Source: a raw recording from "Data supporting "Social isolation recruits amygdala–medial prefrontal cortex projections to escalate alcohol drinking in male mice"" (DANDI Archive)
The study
The authors image neurons of the basolateral amygdala (BLA) or medial prefrontal cortex in male mice, before or during social isolation, in a cued two-bottle drinking task or a resident-intruder test. They ask how isolation and the amygdala-prefrontal pathway affect alcohol drinking and neural responses to alcohol and social contact.

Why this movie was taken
It is one of many recordings and was not chosen for what it shows, so it may be uneventful. Mouse Cohort16-M1-2 (male, P149), before isolation, moves freely with a head-mounted one-photon miscope (miniscope) over a GRIN lens in the BLA. GCaMP7f brightens when a neuron is active. Left: background-filtered fluorescence at fixed contrast. Right: each pixel minus its 25th percentile in this clip, a difference and not dF/F. The clip runs 0 to 59.7 s in 200 frames, about 0.3 s apart, each averaging 3 raw frames, so fast changes are blurred. Cue light at 9.8 s (trial 30 of 30) signals about a minute of access to 15% alcohol and water; 3 water licks at 37.2 to 37.7 s, no alcohol licks recorded. No scale; motion and bleaching uncorrected; the view may be rotated or mirrored.

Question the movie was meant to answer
Does BLA fluorescence change during a drinking trial and, if so, where and when relative to the cue and licks?

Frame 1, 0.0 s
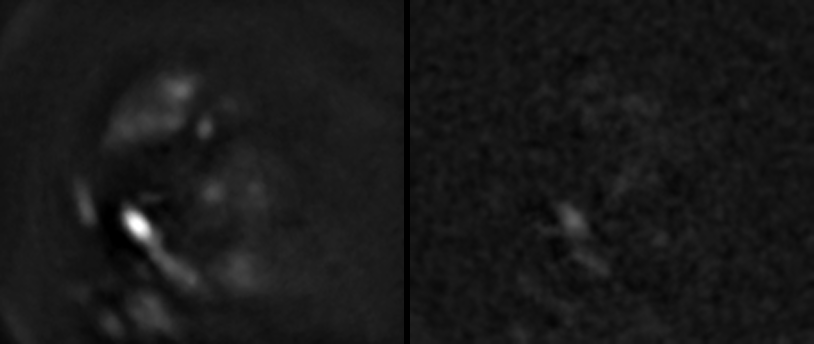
The basolateral amygdala is a cortex-like nucleus of mostly glutamatergic principal neurons, held in check by local GABAergic interneurons. It learns what cues and tastes are worth and passes that value to prefrontal cortex, striatum and central amygdala. When a neuron here fires, calcium enters through voltage-gated channels and GCaMP7f brightens within about a tenth of a second. After a few spikes it fades within a second or so, but heavy calcium loading can take longer to clear. This trial, the last of 30, probes whether these cells respond to a light predicting alcohol and water, or to licking, in a mouse not yet isolated and probably well practised with the cue.

Now, almost ten seconds before the cue, the population is near its quiet level. One intense elongated source with a dimmer tail, plus several softer patches, fluoresce steadily; these may be cells with high resting signal, blurred clusters or bright tissue at an edge, since one-photon light mixes depths. The clearest rise in the difference view is not the intense source itself but a compact spot on its flank, probably a separate cell that is mildly active or still recovering from earlier firing. The tail also stands slightly above its floor, where small brain motion would look similar.

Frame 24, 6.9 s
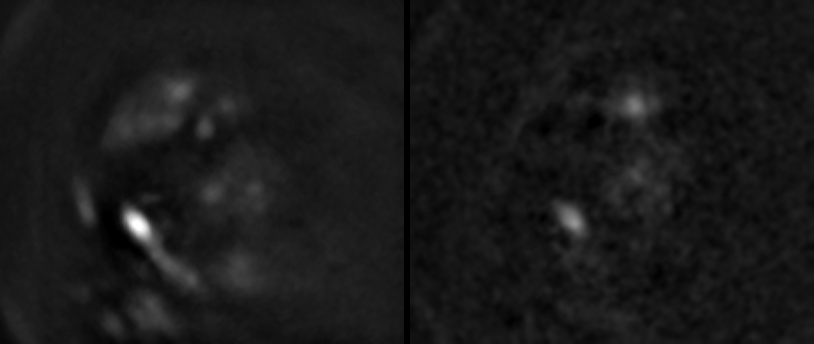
Two BLA cells are active together before the cue, so the light cannot be the trigger. One is a faint compact source beside the small round one; the other sits on the flank of the intense elongated source. Both are near their floors at 3.6 s, rise together from 3.9 s, peak at about 4.2 to 5.4 s and sag by 6.6 s. Both then jump again at 6.9 s, so this is a second round of firing rather than one long plateau. A steep rise followed by a decline over two to three seconds fits bursts of spikes loading GCaMP7f with calcium. Such paired timing in separate places suggests shared input, perhaps from movement, arousal or expectation, though which applies here is unknown.

The brain does shift slightly around 3 to 4 s, giving light and dark edges along the intense source. The flank cell's signal is compact and outlasts that shift, while the core of the intense source does not follow it, so motion is an unlikely cause.

A diffuse mid-field patch also lifts weakly, is highest near 2.1 to 2.4 s and has mostly sagged by 3.6 s, perhaps out-of-focus cells or neuropil.

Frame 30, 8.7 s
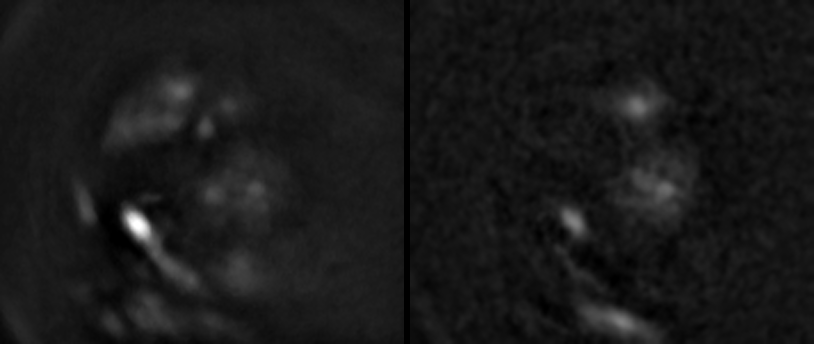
BLA activity now rises almost together at four separate sites, still before the cue, so this is spontaneous or tied to behaviour, not a response to the light. From about 6.9 s the two already active cells climb again, a source near the field edge leaves its floor, and the mid-field patch brightens around a compact spot. The edge source is strong from 7.5 to 8.1 s, peaks near 7.8 s and eases by 8.7 s; its stretched shape is probably lens distortion of one or a few somata. The cell beside the intense source peaks at 7.2 to 7.5 s and the one beside the small round source at 7.5 s, and both then decline. Each fast rise and slower fall fits a burst of spikes loading GCaMP7f with calcium, then fewer spikes.

The mid-field spot instead holds near its new level within a broad halo, which supports a focal neuron amid out-of-focus cells or neuropil, probably still firing.

Onsets within a few tenths of a second at scattered places strengthen the case for a shared drive, such as arousal or movement. A slight tissue shift at this moment cannot explain compact sources that then fade over seconds at different rates.

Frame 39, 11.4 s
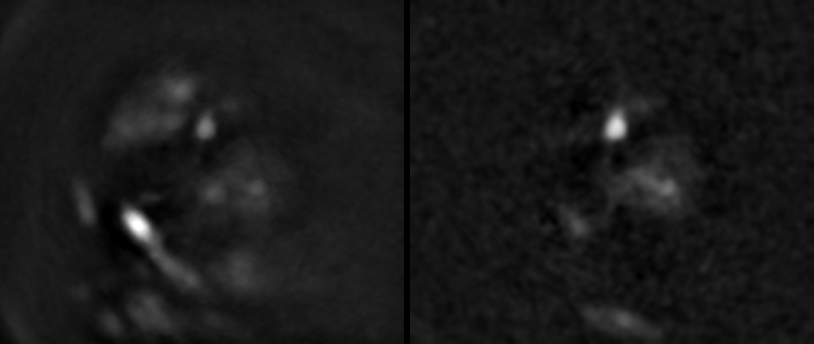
A single BLA neuron, or a tight pair, now fires hard, 1.0 to 1.6 s after the cue. The small round source beside the earlier active cell sits at its floor through 10.8 s and is the strongest riser in the field by 11.4 s. So steep a jump in one soma-sized spot, without a matching jump in its neighbours, fits a spike burst flooding the cell with calcium better than motion or bleaching.

The burst follows the light but is late for a direct sensory response; basal amygdala neurons in rats answer conditioned tones within about 50 ms (PMC8159982), and a light need not add a full second. It could instead accompany orienting, approach or a decision, or be coincidence; one trial cannot tell.

No abrupt population response appears at 10.2 s. The earlier cell, the cell beside the intense source and the edge source were already fading before the light and keep declining, probably as firing tapers and calcium clears, so this is not clear cue-driven inhibition. The mid-field patch stays raised, its halo easing slightly.

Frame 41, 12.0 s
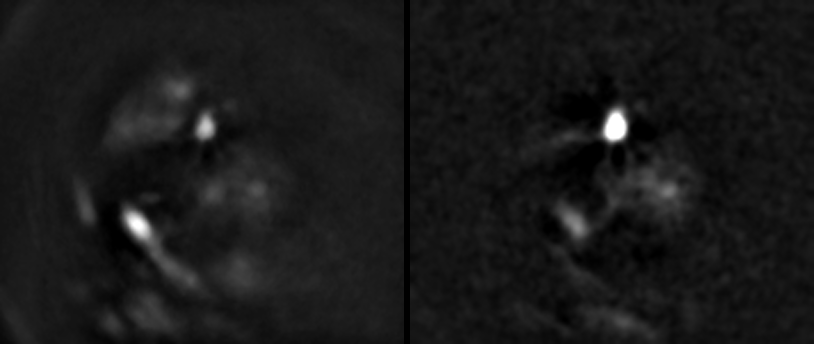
The BLA neuron keeps firing rather than giving one brief burst, and its branches now light up. Its GCaMP7f signal climbs steeply from 11.4 to 11.7 s and a little more by 12.0 s. Since the sensor nears its peak within about a tenth of a second of a spike, a rise this long means new spikes keep adding calcium faster than the cell clears it. The peak, if reached, is at least 2.2 s after the cue, which further favours approach, a decision or internal state over a direct light response.

Fine strands radiate from the soma on several sides, one sideways and others branching toward the mid-field patch and the intense source. They brighten with the soma while the tissue barely moves, so they are probably dendrites filling with calcium as spikes spread back into them. The dark rim between them is probably a background-filter effect, not inhibited neighbours.

The cell on the flank of the intense source, which was active before the cue, rises again at 12.0 s, doubling its signal within 0.6 s. The edge source fades further and the mid-field patch eases slightly, so recruitment remains sparse.

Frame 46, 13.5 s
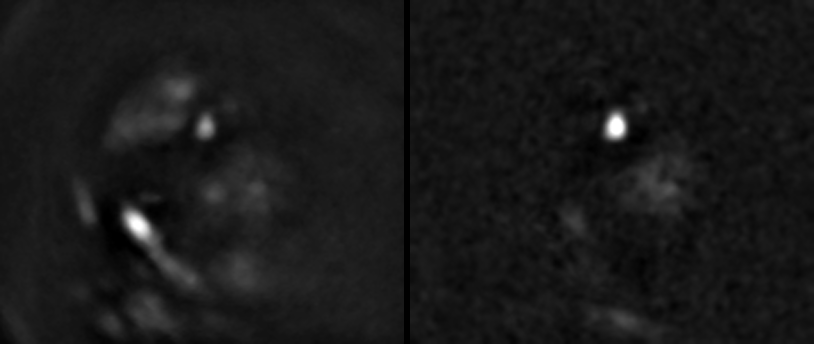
The BLA neuron's burst is winding down: calcium is now pumped out faster than new spikes bring it in. Its GCaMP7f signal peaks at 12.0 s and declines gradually, yet the soma still stands far above its floor at 13.5 s, 3.7 s after the cue. The difference view clips the soma, so the raw view shows the decline better: it falls with a time constant of about 3 s. Either firing tapers or a heavily loaded soma clears calcium and sensor signal slowly.

The distant strands lose about half their signal by 12.3 s and vanish by 12.9 s, while the stems next to the soma last a little longer. This order fits dendrites, whose thin branches have more membrane for their volume and clear calcium faster. Their early silence suggests that vigorous firing stopped soon after the peak, so much of the soma's lingering signal is probably clearance, although sparse spikes could be too weak to show in the branches.

The cell beside the intense source also subsides, from its own peak at 12.0 s to about a third of it by 13.5 s. The mid-field patch eases, and no new cell clearly joins, so post-cue activity stays sparse.

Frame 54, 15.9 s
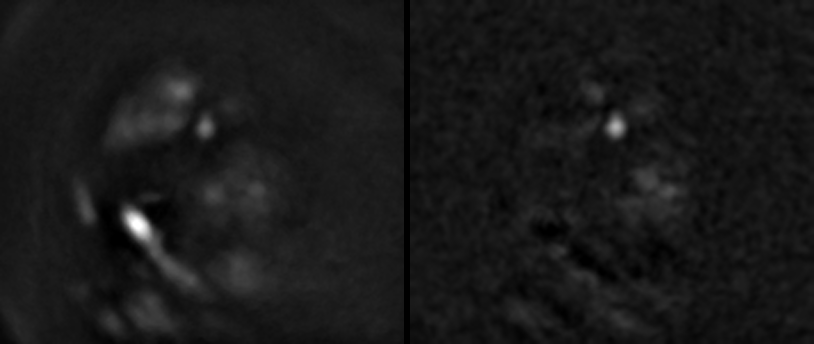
The BLA neuron's burst keeps subsiding without a clear second burst. Its GCaMP7f signal falls smoothly from 13.5 s, yet the soma is still the strongest riser in the field at 15.9 s, 6.1 s after the cue. The fall follows a single exponential with a time constant of about 3 s, and the dendrites have stayed dark since 12.9 s, so slow clearance of a large calcium load now looks likelier than continued strong firing; sparse spikes cannot be excluded. No lick is recorded until 37.2 s, so this episode is not a response to drinking.

In the mid-field patch, the broad halo fades while two compact spots persist, consistent with two neurons staying active or still clearing calcium as the surrounding neuropil or out-of-focus cells quieten. The cell beside the intense source is almost back at its floor. A soft patch above the burst cell lifts weakly from about 14.7 s, perhaps another cell becoming active. Dark bands around the intense elongated source by 15.9 s suggest brain motion rather than inhibition, and make that small late rise less certain.

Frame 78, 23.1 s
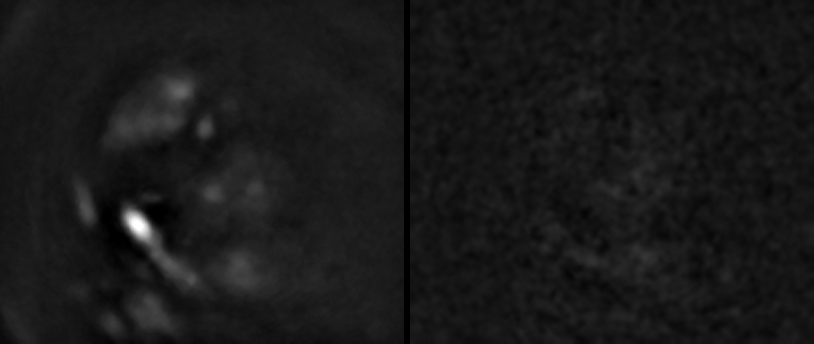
The BLA cells in view have fallen nearly quiet while the drinks are still available, so this trial so far shows no sustained activity marking access. The burst neuron's GCaMP7f signal keeps falling from 15.9 s, is faint by 19.5 s and reaches its floor around 21.9 s, about 12 s after the cue. With no visible second rise, the decline keeps nearly the same exponential course as before, which fits slow clearance of a large calcium load better than firing that happens to taper so evenly. Bleaching cannot explain it, since the cell began from that same floor before its burst.

The mid-field patch fades in parallel, its two compact spots last standing out weakly at 20.7 s, perhaps because a shared drive is waning. One of the two keeps a resting glow and so remains visible without extra activity; the other merges into the background. The soft patch above the burst neuron stays weakly raised to about 19 s and then also fades.

The dark bands by the intense source vanish by 17.1 s, return at 19.5 s and vanish again, which favours brain motion over inhibition.

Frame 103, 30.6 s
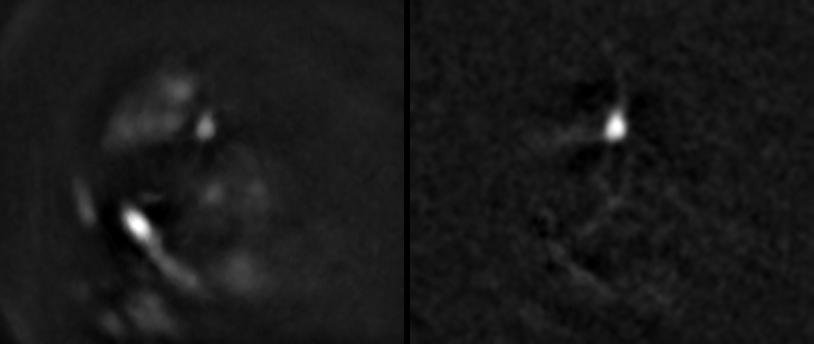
The same BLA neuron bursts again, abruptly, after about 8 s at its floor. Its soma is quiet through 30.0 s, barely stirs at 30.3 s and by 30.6 s is again the strongest riser, while the mid-field cells stay near rest. This comes roughly 20 s after the cue and over 6 s before the first recorded lick, so neither directly triggers it. A repeat so far from the light weakens any specific link between the first burst and the cue; approach, exploration, shifting arousal or spontaneous firing are all possible.

Fine strands return with the burst, one tapering from the soma away from the mid-field patch, one sideways and others branching below it. They reappear along much the same paths as at 12.0 s, and a pattern this alike does not appear while the soma is silent, even when the tissue moves. This strongly supports dendrites of this neuron, with spikes probably carrying calcium into the processes. The cell beside the intense source, which rose with the first burst, stays at its floor this time, so the two cells are not tightly coupled.

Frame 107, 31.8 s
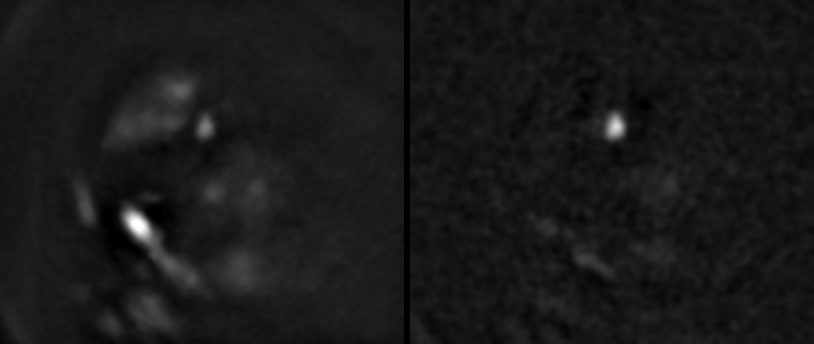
The BLA neuron's second burst peaks and begins to subside: its GCaMP7f signal is strongest around 30.9 s and falls steadily to 31.8 s, with the soma still the strongest riser in the field. Spiking has therefore probably slowed, and calcium export now outpaces entry. Like the first burst, it rises quickly and falls gradually, though its peak is only a little over half as high, this time ending its climb more than 6 s before the first recorded lick.

The fine strands hold through 30.9 s and drop by more than half by 31.2 s, while the soma stays strong. This is the order seen in the first burst and fits thin dendrites clearing calcium first. The speed is plausible for the sensor, since jGCaMP7f halved in about 0.28 s in fly neurons (PMC10060165). Their exact outline varies between moments, as expected for faint branches near the noise. The tissue shifts little at the peak, so movement of the image does not explain them.

At 31.8 s the compact mid-field spot also rises, to about a third of its height around the cue. The intense source's tail lifts at the same time, so a small shift may contribute, but this could be the start of modest activity there.

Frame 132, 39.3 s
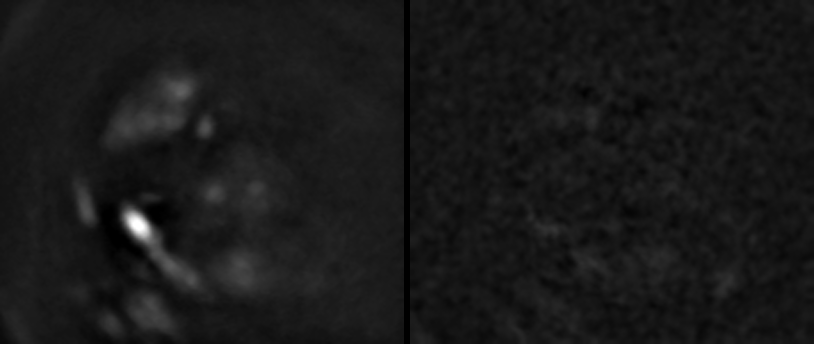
The BLA neuron's second burst dies away before the mouse drinks, and no clear response to water follows. Its GCaMP7f signal falls smoothly from 31.8 s, is faint by 35.4 s and is almost at its floor at 36.9 s, just before the first lick. No new rise appears during the licks, and at 38.1 s, 0.4 s after the last lick, and again at 39.3 s, no soma stands out. A strong lick-evoked transient should still be partly visible at 38.1 s, but a weak or very brief one could be missed.

This decline takes about 6 s from its peak, against roughly 10 s for the first burst, but the time constant is about 3 s in both. The smaller burst simply has less signal to lose, so the same clearance process can account for both without invoking longer firing after the first.

The compact mid-field spot stays raised from 31.8 to 35.7 s, at about 40% of its height around the cue, then drops by 36.6 s. That plateau probably reflects several seconds of modest firing, ending just before the licks. Light and dark edges near the intense source at 36.3 to 36.9 s suggest brain motion, possibly from approaching the spout, which may exaggerate the drop.

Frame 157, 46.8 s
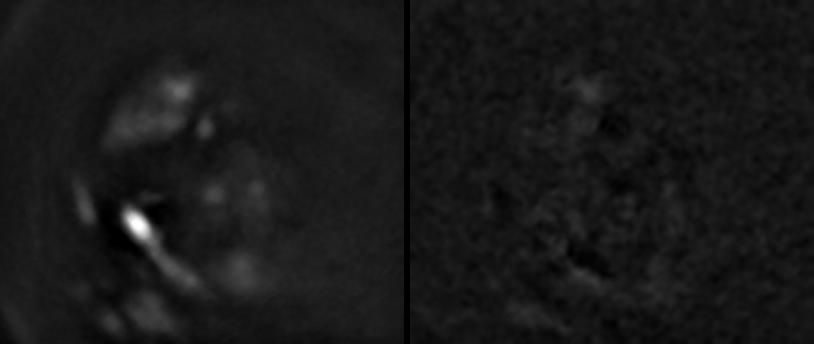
The BLA cells in view stay near rest from about 1.6 to 9 s after the last lick, so the brief water drink is followed by no clear delayed or sustained response. The neuron that burst twice does not fire visibly again, and the mid-field cells keep only their resting glow.

The intense source and its tail stand out strongly at 40.5 s but are near their floor by 41.7 s. A dark band then lies along one flank of the tail, whereas at 43.2 and 46.8 s dark and light edges have swapped sides. That reversal fits tissue shifting in opposite directions better than a calcium transient. The burst neuron and its dendrites stay dark through these shifts, so tissue movement alone does not produce its signals.

From about 44 s the soft patch above the burst neuron climbs gradually, and by 46.8 s it is raised about as much as at 16 to 19 s, which suggests slow, weak activity there. The neuron's own spot dips slightly below its floor over the same period. Bleaching, a small fall in resting signal or the background filter's response to the brightening patch could each do this, so inhibition cannot be claimed.

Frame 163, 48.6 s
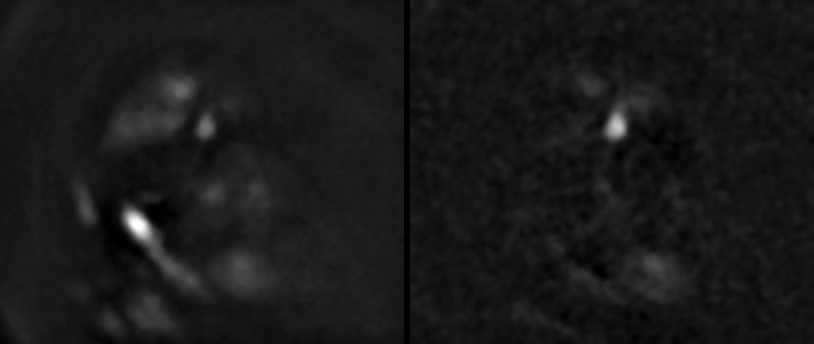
The twice-active BLA neuron begins a third burst, and a separate patch has become active just before it. The neuron's soma lies slightly below its floor through 48.3 s, then is the strongest riser by 48.6 s, so many spikes probably loaded it with calcium within about 0.3 s. This is nearly 39 s after the cue and 11 s after the last lick, so neither is an immediate trigger. The three bursts begin roughly 18 to 19 s apart, but three events cannot establish a rhythm.

The soft patch beyond the intense source's tail rises at 47.7 s and stays up, probably out-of-focus cells or neuropil firing. Its earlier start argues against one simultaneous input. At 48.6 s the source beside the burst neuron, active before the cue, also lifts weakly.

Before the burst, the neuron's dip stayed soma-sized for over a second. Its resting level has drifted down slightly through the clip, so bleaching or a lower resting signal is likelier than motion. Faint dendrites again begin to appear with the burst, along paths seen before, whereas shifted edges at 46.8 to 47.7 s came without any, so the burst does not depend on tissue movement.

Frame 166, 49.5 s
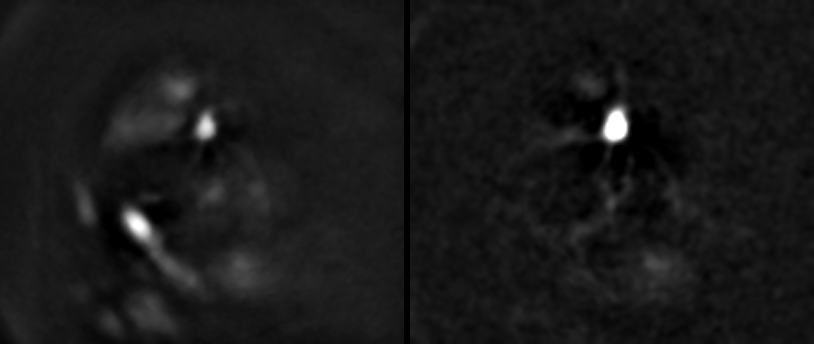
The BLA neuron's third burst is still building, and in two stages. Its soma brightens in the raw view at each step; the climb slows between 48.9 and 49.2 s, then jumps by half again at 49.5 s, when the difference view is already clipped. A second volley of spikes has therefore probably reloaded the cell before it could clear the first.

The branching strands brighten with it and are strongest at 49.5 s, following the same paths, without displacement, as in the two earlier bursts. A fixed tree that appears only when this soma fires is best explained by its own dendrites filling as spikes spread back into them. The strands that seem to converge below the soma probably overlap in this projected view. The dark surround deepens in step with the soma, which supports a filter effect rather than inhibited neighbours.

The source beside the soma, active before the cue, is weakly raised to 49.2 s and gone by 49.5 s, though the deepening surround could mask it. The patch beyond the tail eases slightly, so this burst remains largely one neuron's own event.

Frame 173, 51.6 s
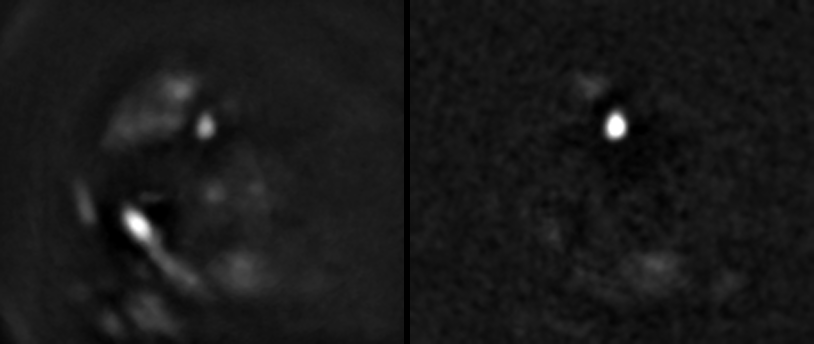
The BLA neuron's third burst peaks near 49.5 s and is now subsiding, so spiking has probably slowed enough for calcium export to outpace entry. Its GCaMP7f signal falls gradually through 51.6 s, although the soma remains by far the strongest riser. A fast climb and slower decline have now marked all three bursts. With no recorded lick since 37.7 s, this one has no drinking event to explain it.

The distant dendrites lose about half their signal by 49.8 s and reach background by about 51 s, while two short stems hold their positions beside the soma, stay bright at 49.8 s and fade mostly over the next second. Distal branches first, then stems, then the soma over many seconds is the order expected if thin processes clear calcium faster. It also suggests that strong firing ended soon after the peak, leaving the soma's signal mainly to slow clearance, with sparse spikes still possible.

The patch beyond the intense source's tail and the one above the neuron stay weakly raised, consistent with modest separate activity, but no other cell clearly joins the burst.

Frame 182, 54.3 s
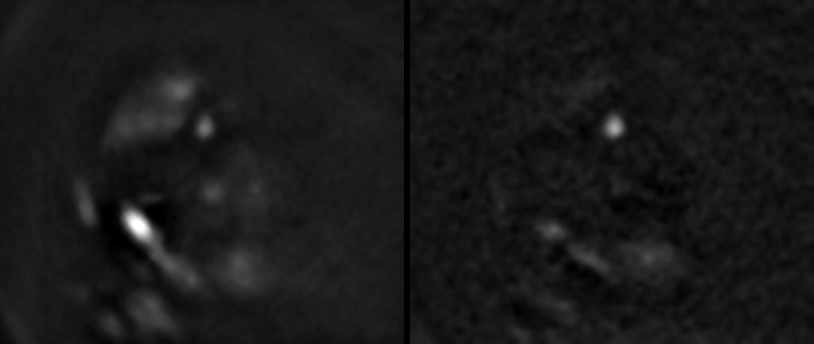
The BLA neuron's third burst keeps running down with no visible re-ignition, so calcium export still outpaces whatever entry remains. Its GCaMP7f signal falls smoothly at each step and no longer clips in the difference view by 54.3 s, yet the soma is still the strongest riser nearly 5 s after its peak. Sparse, tapering firing would prolong the signal this way, but so would clearing a large load, and this smooth curve cannot separate them. The dark surround fades along with the soma, further supporting a filter effect over inhibited neighbours.

The intense source and its tail lift at 52.2 s, nearly vanish by 52.5 s and lift again at 54.0 to 54.3 s. Losing the signal within 0.3 s along the whole structure is too quick for ordinary GCaMP7f decay, so brain motion or a focus shift is likelier than firing.

The patch beyond the tail stays weakly raised, consistent with modest separate activity, while the one above the neuron fades; no new cell clearly joins.

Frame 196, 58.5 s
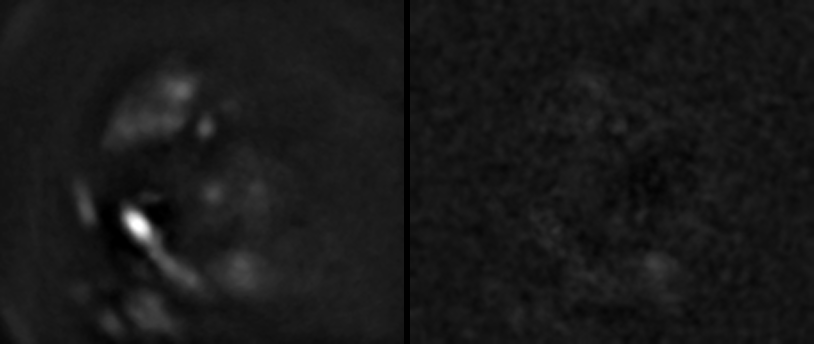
The BLA neuron's third burst has run out: its GCaMP7f signal falls steadily from 54.3 s, is faint by 57.9 s and is barely above its floor at 58.5 s, about 9 s after its peak. The time constant is a little over 3 s, close to that of the two earlier bursts, although their peaks differ about twofold. The smaller second burst therefore reached the floor sooner mainly because it had less signal to lose. A fixed decay rate, together with dendrites that darkened within about a second or so of the peaks, fits slow clearance from the soma better than firing that tapers for many seconds; both may still contribute.

The intense source and its tail stand out with a dark flank at 54.9 and 55.8 s, the largest tissue shift in the clip, then largely flatten by 57.0 s. The neuron declines smoothly throughout, so such shifts neither create its signal nor reliably accompany its firing.

The patch beyond the tail dips during that shift and then stands weakly raised, at about half its height near 48 s, consistent with low ongoing activity or slow clearance. In this trial, no burst is tightly locked to the cue or the licks.

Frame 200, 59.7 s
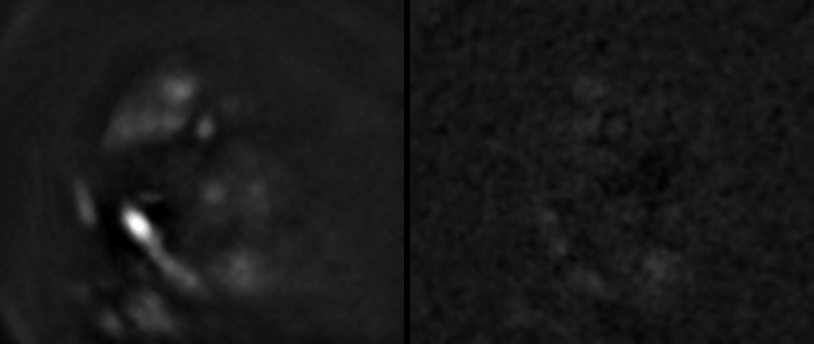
The BLA cells in view end the clip near rest, about 50 s after the cue and 22 s after the last lick. The thrice-active neuron reaches its floor with no new burst; only a faint ring remains at its soma, too weak to count as firing. Its bursts began 18 to 19 s apart, so the clip stops before a fourth would test that spacing.

The patch beyond the intense source's tail stays weakly raised, consistent with low ongoing activity. The intense source and its tail lift briefly together at 58.8 to 59.1 s, then mostly flatten, again resembling tissue movement.

The mid-field cells sit slightly below their floor, which could reflect lower resting calcium, bleaching or a fading background, so inhibition cannot be claimed. Overall, a few cells active together before the cue, followed by one neuron's repeated bursts, fit this trial better than a population response to cue or water.

